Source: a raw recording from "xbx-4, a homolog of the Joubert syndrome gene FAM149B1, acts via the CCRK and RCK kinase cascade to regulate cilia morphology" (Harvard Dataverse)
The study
The authors filmed GFP-tagged XBX-4 in sensory cilia of live worms, in wild type and in dyf-18 mutants (DYF-18 is the worm CCRK kinase), in AWA, amphid and phasmid neurons, to make kymographs and measure particle velocities where possible. All recordings were deposited, including ones filed as not moving or discarded, so particle movement should not be assumed here.

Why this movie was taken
It is one of several wild-type AWA recordings. It shows the head of a live worm at the cilia of the AWA olfactory neuron. Grey is XBX-4::GFP, from a gpa-4-derived AWA promoter (promoter and tag order inferred from the file name); dendrites and tissue autofluorescence may also appear. One channel (488 nm), single plane, 512 x 512 px, 0.133 µm per pixel (field about 68 µm), 161 frames 0.301 s apart, 0 to 48.1 s. No stimulus is recorded; age, immobilisation and body orientation are unknown. Smoothed lightly, fixed contrast with gamma 0.59 (bright spots may clip), no bleach correction. Probably motion-aligned: shifting black edges and whole-image jumps or rotations can be artefacts. Structures leaving the single plane are lost.

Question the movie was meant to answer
How is XBX-4::GFP distributed in wild-type AWA cilia, and does any of it move along them over time?

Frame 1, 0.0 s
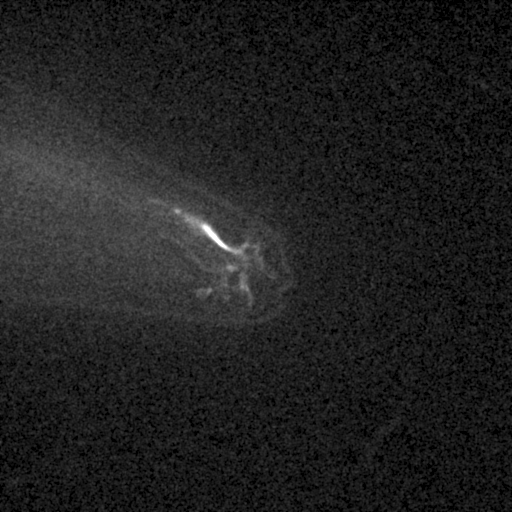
The system is a wild-type AWA olfactory neuron, whose dendrite runs to the worm's nose and ends in a branched cilium embedded in the amphid sheath glia. In AWA, odorant receptors such as ODR-10, the diacetyl receptor, sit in the ciliary membrane, and branching gives them more surface. Because cilia cannot make protein, AWA cilia are built and supplied by intraflagellar transport (IFT), with kinesin-2 motors carrying cargo outward along microtubules and dynein returning it. In other work, IFT in AWA was seen in the primary stalk and only very rarely in the thin branches, and AWA cilia kept their gross shape for up to a day after IFT was blocked (PMC11593760). XBX-4 is the homolog of a Joubert syndrome protein and is being compared with the CCRK kinase DYF-18; kinases of this family regulate cilium length and IFT in other systems, and DYF-18 helps shape AWA's branched cilium (PMC9391949). The recording tests whether XBX-4 rides along the cilium or stays in place.

At the start, XBX-4::GFP is strongly concentrated in one stretch about 4.5 µm long, probably the proximal ciliary shaft. That is longer than the roughly 2.5 µm AWA stalk bleached in that study, so it may include the ciliary base; no marker decides this. Behind it lie a weaker segment with a small bright spot and, about 3.5 µm farther back, a fainter spot, likely near the ciliary base or in the distal dendrite. Toward the nose, XBX-4 is much dimmer but reaches thin, irregular branches, and a faint process runs back beside the shaft; some of these may belong to the partner AWA. So XBX-4 enters the branches but is enriched proximally. A single frame cannot separate stable binding from steady traffic, and the brightest stretch is clipped.

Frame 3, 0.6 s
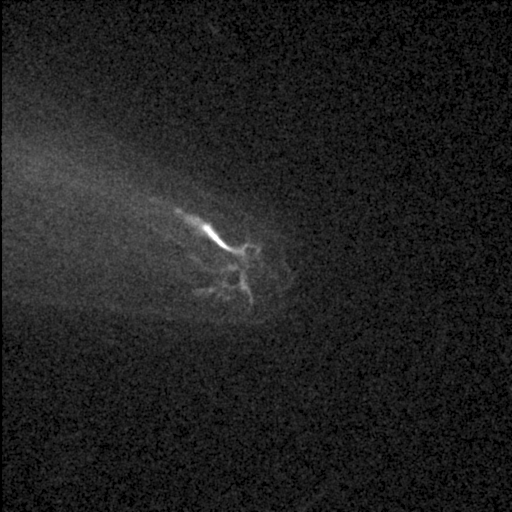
XBX-4 keeps its proximal enrichment over this 0.6 s: the bright shaft stretch holds its length and place. The small spot behind it stays put but loses about a third of its contrast. No XBX-4 particle can be followed leaving either one. That is a weak test, because IFT in other worm cilia runs at roughly 0.5–1.3 µm/s, so a particle would cover less than 1 µm here, and a near-saturated shaft could hide it.

The branches look a little different: a small loop at the shaft's distal end and the branches of the arbor beyond it sharpen, while fine processes nearer the nose tip fade. The head probably shifted slightly through the focal plane, bringing different branches into focus, and the spot's dimming in place fits that too. Branch growth or XBX-4 redistribution would be unlikely to change so many branches together this quickly. The faint process running back beside the shaft is unchanged. The sharper view strengthens the case that XBX-4 extends into fine ciliary branches.

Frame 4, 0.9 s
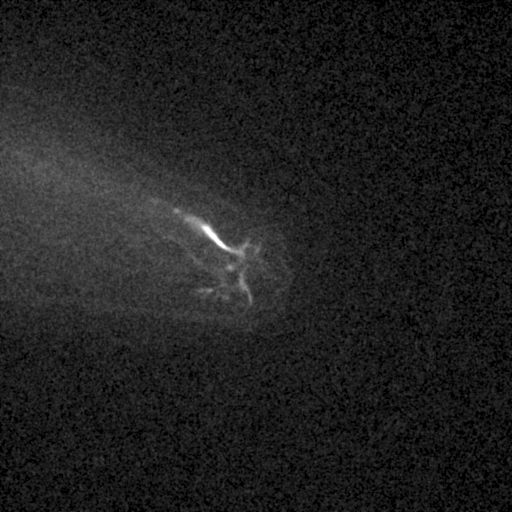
The AWA cilium keeps XBX-4 concentrated in the proximal shaft, with no measurable change in 0.3 s. The fine process running back beside the shaft for roughly 8 µm is easy to follow here, but it carries the same dim XBX-4 as at the start, so this is a standing branch rather than growth or transport into a new one. It could belong to this AWA or its partner.

The loop at the shaft's distal end now resolves into separate short prongs, and the ring-like part of the arbor breaks up. The earlier "loop" was therefore probably branches overlapping in projection. A compact spot in the arbor brightens again to the level it had at 0.0 s. It stays in one place and has no traceable path, so it is more likely a branch crossing the plane than a moving XBX-4 particle.

The spot behind the shaft stays in place at about its 0.6 s level, dimmer than at the start, which a small focus change could explain as well as a loss of XBX-4. Directed transport is still not visible.

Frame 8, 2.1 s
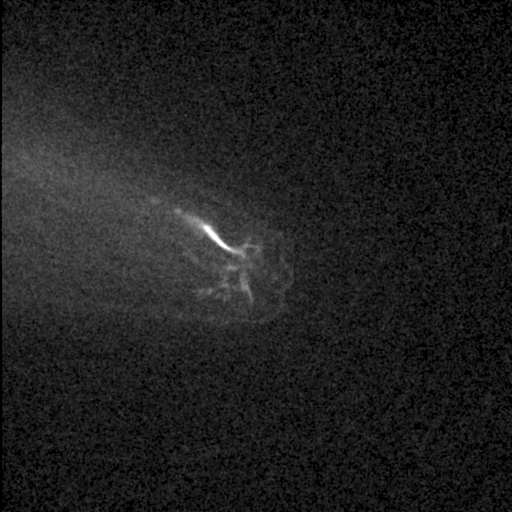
The AWA cilium still holds XBX-4 mostly in its proximal shaft. The bright stretch and the spot just behind it keep their spacing over 1.2 s, long enough for an IFT particle at typical worm speeds to cover about 0.6–1.5 µm, yet none can be followed.

The second XBX-4 spot, about 3.5 µm farther back along the same line and probably in the distal dendrite, becomes clear again. It was already visible at 0.0 s, faded by about 1.5 s and then returned in the same place, so this is not an arrival. It may be a vesicle or a local accumulation. Its return while the process beside the shaft fades slightly fits another focus change better than transport or branch retraction.

The arbor's compact spot now looks like a short bar joined to neighbouring branches, supporting a branch crossing the plane rather than a moving XBX-4 particle.

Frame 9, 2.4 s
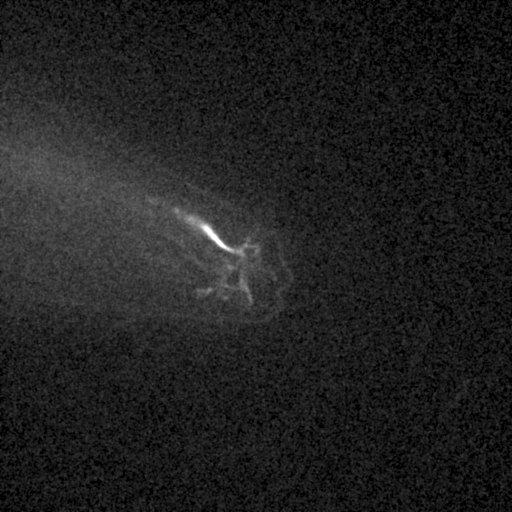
The AWA cilium does not visibly change in this 0.3 s. The bright proximal shaft, the process running back beside it and the nearer spot behind it all keep the signal they had at 2.1 s, within the noise of a single frame. The process is still dim but traceable along much of its course, as expected of a lasting branch carrying a little XBX-4.

The farther spot behind the shaft looks more like a faint streak, and the arbor's branches again outline a small gap, as they did earlier. Neither change comes with a shift of signal along the dendrite or cilium, so small differences in focus and noise explain them better than XBX-4 departing or branches remodelling. With so little time elapsed, the absence of a trackable particle says little about IFT.

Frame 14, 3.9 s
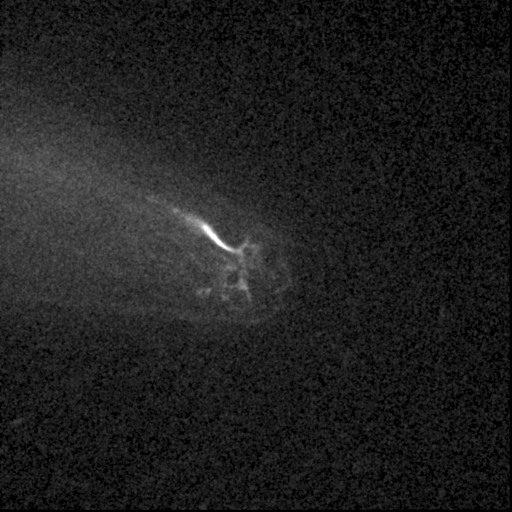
The AWA cilium holds its XBX-4 pattern for another 1.5 s. The proximal shaft keeps its shape, although its rear part is now about 8% dimmer than at the start while its distal end is unchanged. That small loss is as easily bleaching or focus as XBX-4 leaving. An IFT particle at typical worm speeds would cover about 0.8–2 µm in this time, yet none can be followed from the shaft into the branches. Steady traffic could still be hidden by the dense shaft signal or by the small amount each particle carries.

The arbor again outlines a small gap, more sharply by 3.9 s, while the process running back beside the shaft loses about a quarter of its contrast and the nose outline softens. This mixed change again fits a fixed set of branches tilting through the plane. A branch at the arbor's rear edge looks like separate patches, probably parts of one process in focus rather than XBX-4 particles breaking away.

Behind the shaft, the nearer spot remains distinct in its original place, and the farther one lies on a faint line, probably the distal dendrite. XBX-4 there may therefore be continuous, with local accumulations.

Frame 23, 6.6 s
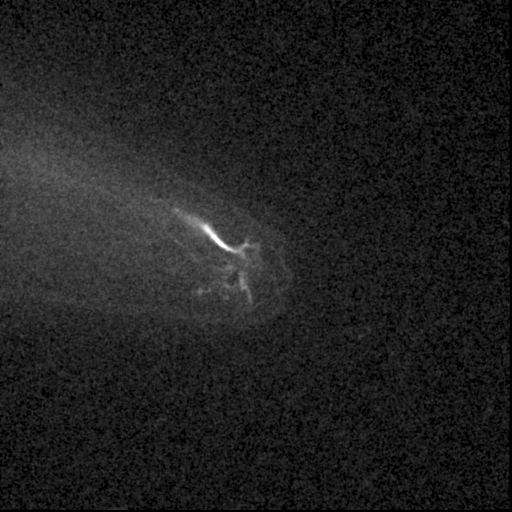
The AWA cilium keeps XBX-4 in its proximal shaft, but the distribution within the shaft has begun to shift. Over these 2.7 s the rear part dims by about 10% and the distal end brightens by about as much, with the outline unchanged and no gap or bright packet travelling along it. An IFT particle at typical worm speeds would cover about 1.4–3.5 µm in this time, so a change this gradual does not look like a single train. Bleaching alone cannot brighten the distal end. The head probably tilts, bringing the front of the shaft toward the focal plane as the rear leaves it, though a slow drift of XBX-4 forward would look similar.

The branches change mainly in visibility. The process beside the shaft stays faint, and the spots behind the shaft slowly dim in place. At the shaft's distal end, the prongs briefly close into a loop, then look like an open fork, again fitting overlapping branches at different depths. Because the link between shaft and arbor is weak in this plane, the arbor's connection to this shaft, rather than to the partner AWA, remains unproven.

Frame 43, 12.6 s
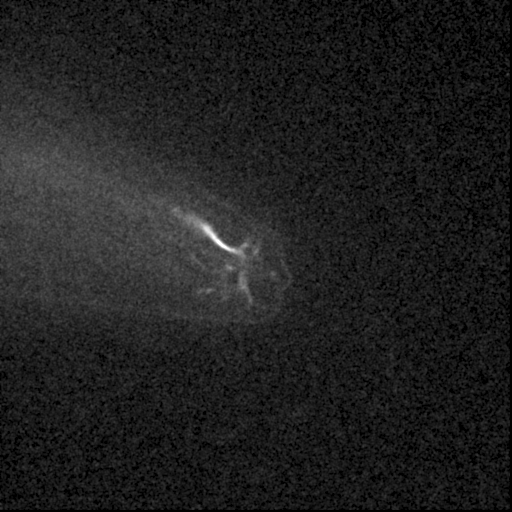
The AWA cilium still holds most of its XBX-4 in the proximal shaft, and the slow shift within it continues. Over 6 s the rear part loses about 12% and the distal end gains about 11%, so the two ends are becoming more alike. IFT at typical worm speeds would cover about 3–8 µm in this time, roughly the shaft's length or more, yet no packet can be followed. Bleaching may contribute to the rear's loss but not to the distal gain. A tilting head remains the likeliest cause, with slow forward redistribution of XBX-4 as the alternative.

The arbor's gap closes into a clear ring around 8.7 s and is less complete by 12.6 s, while the process beside the shaft is visible mainly as a short piece near the arbor. Such changes fit fixed branches tilting through the plane better than remodelling. The link between shaft and arbor stays faint, so a continuous cilium is plausible but unproven.

A small spot near the nose tip is visible again by 12.3 s, at the site where one showed faintly between about 2 and 5 s. With no path leading to it, it is probably a branch tip coming into focus rather than a delivered XBX-4 particle.

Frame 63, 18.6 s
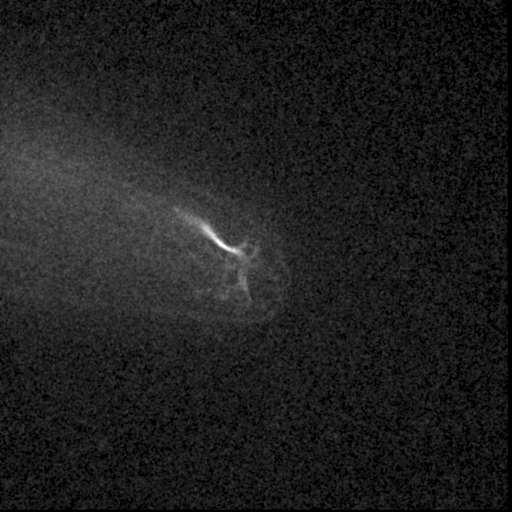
The AWA cilium keeps XBX-4 in the proximal shaft, 18.6 s into the recording, but the rear of the shaft has now lost about 40% of its starting signal while the distal end has gained about a third. At typical worm IFT speeds this is time to cross the 4–5 µm stretch about two to five times, so a shift that is still creeping along is far slower than a single IFT run. It also runs smoothly, without a front or packet. The small spot behind the shaft and the arbor's rear branch dim over the same period. Parts toward the tail thus fade together, which a head tilting through the plane would produce; a slow forward spread of XBX-4 in the shaft is not excluded.

The spot near the nose tip stays visible in much the same place until about 17.7 s, then fades with the nose outline. This supports a fixed branch tip moving out of focus over a delivered particle. The process beside the shaft is fainter by 18.6 s, while the prongs close into a loop again. Fixed branches tilting through the plane still explain these changes better than remodelling.

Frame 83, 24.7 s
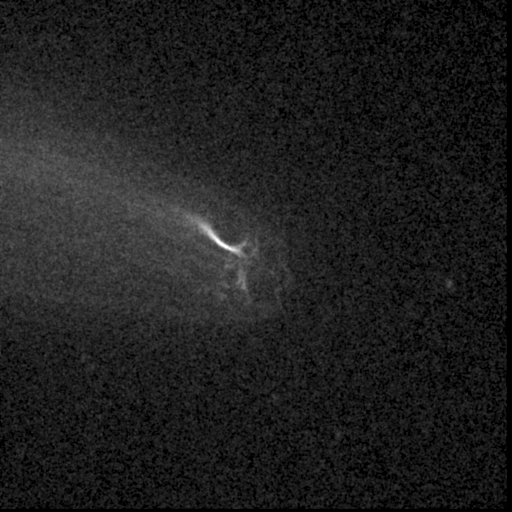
The AWA cilium keeps XBX-4 in the proximal shaft with the same curve, but by the middle of the movie the brightest part has changed ends. The rear has lost about half of its starting signal and the distal end has gained more than half, so the distal end is now the brighter of the two. No packet passes along the shaft or into the branches. The distal edge of the bright stretch has moved forward about 1.5 µm in 25 s, roughly 0.06 µm/s, some ten times slower than IFT. The rear also looks broader and more diffuse, as defocus would make it, so tilt is the likelier cause; slow redistribution of XBX-4 cannot be ruled out.

The spot near the nose tip returns around 21.6 s, close to where it faded earlier, and is no longer distinct by 24.7 s. Repeated appearance at one site, with no path leading to it, further supports a fixed branch tip crossing the plane over a delivered particle. The weaker segment behind the shaft loses its sharp rear end, and the distal loop opens into a fork again, both consistent with a tilt of the head. Faint specks ahead of the nose lie outside the worm, so they are not ciliary XBX-4 traffic.

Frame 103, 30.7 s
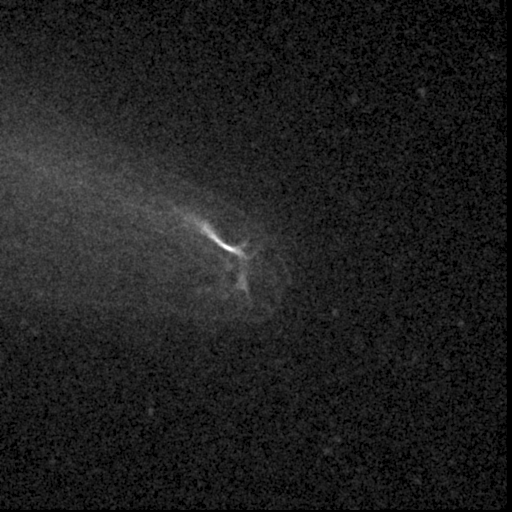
The AWA cilium keeps its XBX-4 in the proximal shaft, and the slow shift toward the shaft's distal end is levelling off. The rear loses a further 12% or so and looks diffuse, while the distal end gains only a few per cent. IFT at typical worm speeds would cover 3–8 µm in these 6 s, and no packet can be followed out of the shaft. The nose outline becomes clearer as the rear softens, so a change of depth, perhaps with bleaching, explains this better than XBX-4 leaving.

The clearest gain is anatomical: a thin XBX-4-bearing process now runs from the shaft's distal end into the arbor with little gap, its signal up by roughly half since 24.7 s. This strengthens the case that shaft and arbor belong to one AWA cilium, although overlap with the partner AWA's branches remains possible in projection. The link could brighten because XBX-4 moves forward into it, but it brightens together with the neighbouring shaft end, as shared focus would predict. Meanwhile the distal loop closes around 25.6 s and reopens into short prongs, again fitting fixed branches tilting through the plane rather than remodelling.

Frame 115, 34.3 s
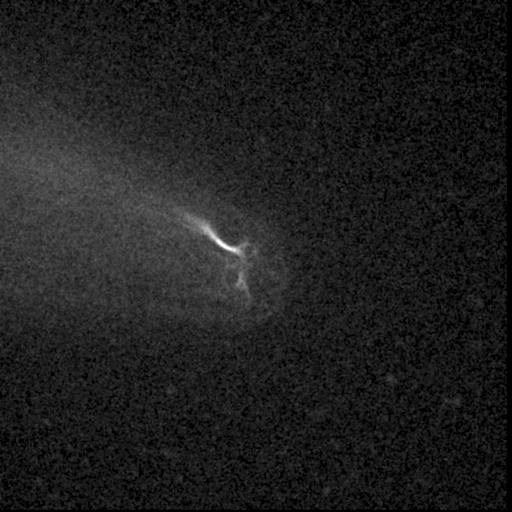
The AWA cilium keeps its XBX-4 in the proximal shaft for another 3.6 s, and the shift within the shaft has stopped. The rear brightens slightly and is crisper by 34.3 s, while the distal end holds or dips a little. Time enough passes for IFT at typical worm speeds to cover about 1.8–4.7 µm, yet no packet can be followed along the shaft or into a branch. Bleaching would not reverse, so the small recovery points to a depth change behind the latest softening. It restores only a few per cent, however, and the rear still carries about half of its starting signal, so most of the earlier loss has not come back.

The thin process joining the shaft to the arbor keeps about the same signal. Its persistence modestly strengthens the case for one continuous cilium. The prongs at the shaft's distal end again outline a loop, and the gap in the arbor is again ringed by branches, in the place where it was outlined earlier. The return of the same loop and gap fits fixed, overlapping branches tilting through the plane better than remodelling or XBX-4 delivery.

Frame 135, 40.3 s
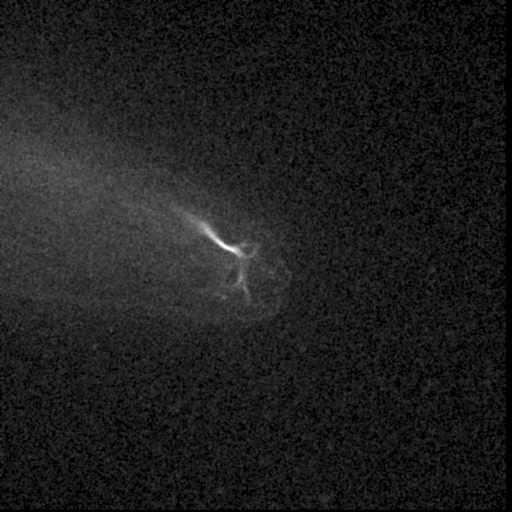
The AWA cilium still concentrates XBX-4 in the proximal shaft after another 6 s, enough time for IFT at typical worm speeds to cover 3–8 µm. The most informative event is a small see-saw. Around 36 s the shaft's rear brightens slightly while its distal end dims by about a tenth, and by about 39 s both have swung back. XBX-4 moving along the shaft would have to go backward and then forward within a few seconds with no visible packet; a head rocking through the focal plane does this easily. It therefore strengthens the view that the larger, slow shift toward the distal end was also mainly tilt, although it does not prove it.

The process joining the shaft to the arbor is slightly stronger and nearly continuous, further supporting one branched cilium bearing XBX-4, though overlap with the partner AWA is still possible. The arbor's rear branch shows again in patches from about 35.2 s, in the place it has occupied since the start. It is separate from the process running back close beside the shaft, which stays very faint. Both look like standing branches that come in and out of focus rather than new growth.

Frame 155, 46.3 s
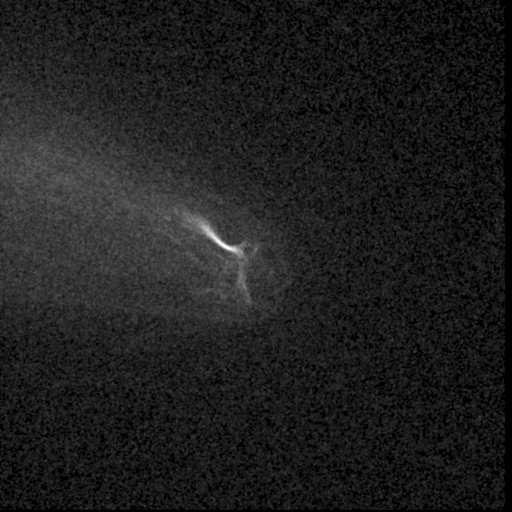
The AWA cilium keeps XBX-4 concentrated in its proximal shaft through another 6 s, with no packet traceable along the shaft or across its junction with the arbor. The rear of the shaft recovers a little, by about a seventh, while the distal end stays level or dips slightly, another small swing of the kind a rocking head would give. The joining process holds the strength it had at 40.3 s and links shaft and arbor almost without a gap, which favours one continuous cilium. The nose outline softens toward the end, while the distal loop opens into prongs, again fitting a small tilt.

From about 44 s, the faint process close beside the shaft is easier to follow, along the course it had at the start, while the arbor's rear branch is still present. They are separate branches, and both have outlasted the recording so far.

Over 46 s, the rear of the shaft has lost about half of its signal and the distal end has gained about 60%, nearly all of it in the first 30 s. Tilt, with some bleaching, remains the likeliest cause. XBX-4 may be retained in the shaft by binding to the axoneme or membrane, but slow redistribution and dim or balanced traffic cannot be excluded.

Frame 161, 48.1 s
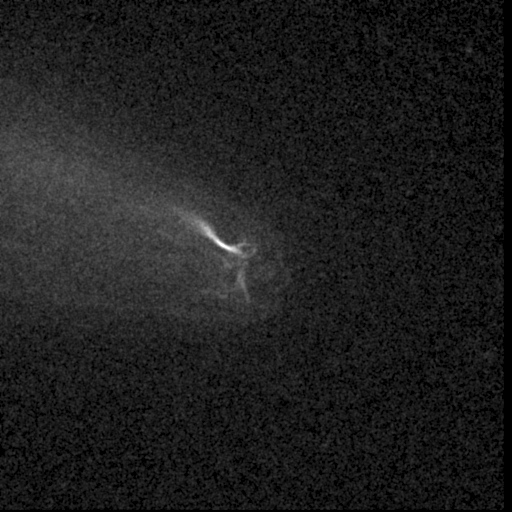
The AWA cilium ends the recording with XBX-4 still concentrated in the proximal shaft, which keeps its curve over these last 1.8 s. No packet can be followed out of it, although IFT at typical worm speeds would cover only about 0.9–2.3 µm in that time. The distal prongs close into a loop again, and the joining process weakens a little, leaving a slight gap before the arbor. The arbor's upper end now looks forked, so what seemed a single link may include overlapping branches; the shaft-to-arbor connection remains likely but unproven. These changes again fit fixed branches tilting through the plane.

Over 48 s, this AWA shows XBX-4 enriched proximally and dimmer in fine branches, with no resolvable directed movement. The shaft's signal did shift, mostly in the first 30 s: its rear ends with about half of its starting level and its distal end about 60% brighter, so the brightest part is now toward the distal end. Tilt explains this best, because structures behind and beside the shaft fade over the same period and the two ends of the shaft see-saw reversibly. Retention in the shaft is then the simplest reading, but the movie cannot measure exchange of individual molecules. Sparse, dim or out-of-plane IFT cargo could have been missed, so it does not show that XBX-4 never rides IFT.

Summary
AWA detects odours with a branched cilium at the nose. In worm cilia generally, kinesin-2 and dynein carry cargo along microtubules by intraflagellar transport (IFT); in AWA, others saw IFT in the primary stalk and only very rarely in the thin branches (PMC11593760). Here, XBX-4::GFP is concentrated in a stretch about 4.5–6 µm long, probably the proximal shaft and perhaps the ciliary base, with weaker signal behind it and dim signal in fine branches (0.0–2.4 s). That enrichment lasts to 48.1 s, and no particle can be followed along the shaft or into a branch.

Within the stretch, the signal shifts. From 0 to about 30 s the rear falls by about 55% and the distal end rises by about 60%, smoothly; both then level off, and the difference persists to 48.1 s. Bleaching cannot brighten the distal end. Head tilt is the likeliest cause, because the spots behind the shaft, the process beside it and the arbor's rear branch fade over the same period, and the shaft's two ends see-saw reversibly within seconds (around 36–39 s). Slow XBX-4 redistribution is not excluded.

The branches fade, reappear and form or open apparent loops (2.4, 12.6, 34.3, 48.1 s) at fixed places. Fixed branches tilting through the plane explain this better than remodelling.

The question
This movie answers the question partly. The distribution is fairly clear: XBX-4::GFP is strongest in the probable proximal shaft and weaker in the branches and the region behind, a pattern kept throughout. No marker confirms these compartments, and some branches may belong to the partner AWA.

For movement, there was no resolvable IFT-like transport during 48.1 s. A kymograph along the shaft and the arbor's main branch shows no run at 0.2–1.5 µm/s above chance. A simulated particle carrying about 20% of the mean local signal would have stood out in the shaft; one carrying 5% would not, and in the branches even 20% would usually be missed. Dim, sparse or out-of-plane cargo therefore remains possible. The slow shift, roughly 0.06 µm/s at the distal edge, is about ten times slower than IFT.

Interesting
1. The bright stretch's peak moves distally by about 2 µm and its distal edge by about 1.5 µm within 30 s. The head probably tilted, but XBX-4 could have redistributed slowly; the rear of the stretch broadens as defocus would predict, yet its middle dims without broadening. Confidence is high that the signal shifts and low that XBX-4 does. Z-stacks over time with a second, stable ciliary marker would separate these.

2. The neuron has two XBX-4 spots behind the shaft, about 3.5 µm apart and visible from 0.0 s, that dim in place without travelling. They could be vesicles or accumulations at the ciliary base or distal dendrite. Another wild-type recording of this set also shows bright spots behind its shaft. Confidence is moderate that they are real and low on identity. Co-imaging with a transition-zone marker such as MKS-5 and a vesicle marker would help.

3. XBX-4 falls sharply from shaft to branches. The shaft may offer binding sites, or may simply be thicker. Confidence is moderate for the drop and low for binding. The receptor ODR-10 recovers only about a third of its AWA stalk signal in 40 s after bleaching (PMC11593760); the same FRAP test on XBX-4 would measure retention, and a co-expressed membrane or volume marker would correct for thickness. Endogenous tagging would exclude overexpression.

